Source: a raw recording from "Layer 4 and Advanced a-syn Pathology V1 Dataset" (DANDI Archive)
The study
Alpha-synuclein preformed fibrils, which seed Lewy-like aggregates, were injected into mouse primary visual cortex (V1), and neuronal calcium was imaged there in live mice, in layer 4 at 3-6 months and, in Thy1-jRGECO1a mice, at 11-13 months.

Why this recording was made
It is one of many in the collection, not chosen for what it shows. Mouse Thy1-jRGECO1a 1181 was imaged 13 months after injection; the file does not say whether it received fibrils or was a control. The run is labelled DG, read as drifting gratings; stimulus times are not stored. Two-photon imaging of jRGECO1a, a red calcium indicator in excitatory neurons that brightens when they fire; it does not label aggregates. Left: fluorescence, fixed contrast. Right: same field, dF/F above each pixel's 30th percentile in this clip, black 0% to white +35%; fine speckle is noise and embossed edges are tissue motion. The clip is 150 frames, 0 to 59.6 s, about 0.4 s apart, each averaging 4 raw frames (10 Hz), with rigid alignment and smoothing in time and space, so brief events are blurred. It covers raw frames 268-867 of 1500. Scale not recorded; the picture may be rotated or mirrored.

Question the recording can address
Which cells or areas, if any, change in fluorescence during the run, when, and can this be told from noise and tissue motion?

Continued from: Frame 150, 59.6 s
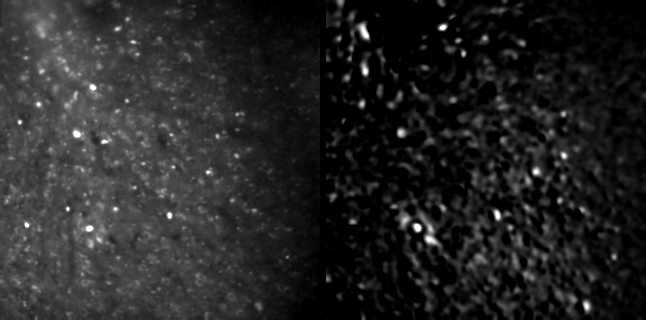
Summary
Excitatory neurons in this mouse's V1 carry jRGECO1a, which brightens when firing lets calcium in and dims as calcium is cleared. Few compact profiles clearly left their resting level. The largest slow signals, each near 45-50% above baseline, were a profile up and right of the stable punctum, which rose from about 1.2 s, peaked near 4.4 s and faded over many seconds, and one left of it, above half its peak from 10.8 to 18.8 s with a sag near 15.4 s. The strongest brief one came at the punctum's upper left at 40.4-40.8 s. Weaker brief signals recurred on its right flank (24.8, 29.6, 38.0-38.4 s) and farther up and left (22.0, 32.4-34.4 s), with another to its left at 55.6 s.

Ten broad rises, peaking at 1.6, 10.0, 13.6, 18.0, 25.6, 31.6, 37.6, 45.2, 51.6 and 57.6 s, shared nearly the same shape, strongest near the lower-left edge, and each fell within about a second. Through the first seven, resting cells and puncta kept their pattern and contrast apart from small sideways shifts, so shared neuropil calcium fits well. From about 44 s lasting displacement began, and the strongest smear came at 58.4 s.

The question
Partly. Several compact profiles change separately from their surroundings. The best are the 40.4-40.8 s transient, when neuropil was low and neighbouring rims were steady; the roughly 8 s signal ending by about 20 s, which held through one broad fall and sagged and recovered while neuropil stayed low; and the slow early profile, which rose on while the first broad signal fell. The right-flank, 22.0, 32.4-34.4 and 55.6 s signals are weaker candidates, and those at 48.8 and 52.4 s, in the same place as the 40.4 s response, are mixed with halo and movement. All could include local focus changes, and none is confirmed as a soma. The teardrop and edge spot, raised at the start, declined slowly, as drift would produce.

The broad rises far exceed speckle. Sideways movement explains many of the rims on puncta but not the smooth rise, and movement often fell before or after its peak, as at 9.2 and 50.8 s. Neuropil calcium is therefore favoured, but a small repeated depth shift cannot be excluded, least of all after 44 s. The later raised puncta are not reliable activity. Grating responses and any fibril effect cannot be judged without stimulus times and treatment.

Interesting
1. The strongest brief candidates cluster around one stable bright punctum; none elsewhere matched the largest three. Neurites there could be unusually active, or a soma could hold a deposit. jRGECO1a does collect in lysosomes as bright puncta that respond poorly (PMC4846379), but a halo can mimic activity. Confidence in the clustering is moderate, in its cause low. Spectral imaging for lipofuscin, a depth stack and later phospho-synuclein staining would help.

2. Two profiles stayed raised for many seconds, whereas jRGECO1a in other, anaesthetised Thy1 mice fell by half in under 0.2 s (PMC6181368). Sustained firing is likelier than slow sensor decay; slow calcium clearance or drift could add to it. In mice seeded through the striatum, cortical calcium-transient kinetics were unchanged although activity rose (PMC8643497), so slow decay should not be assumed to mark synuclein pathology. Faster imaging with a calcium-insensitive reference channel in treated and control mice could test this.

3. The broad rises recur irregularly, 3.6 to 8.4 s apart, and broad fluctuations also occur in a spontaneous run from the same animal, so gratings need not drive them. Neuropil can respond reliably to gratings and fluctuate coherently across V1 (PMC5519560); locomotion, arousal or the stimulus schedule could drive calcium and tissue movement together. The recurrence is certain; its source is not. Synchronised stimulus, running and pupil records with a reference channel would separate these.

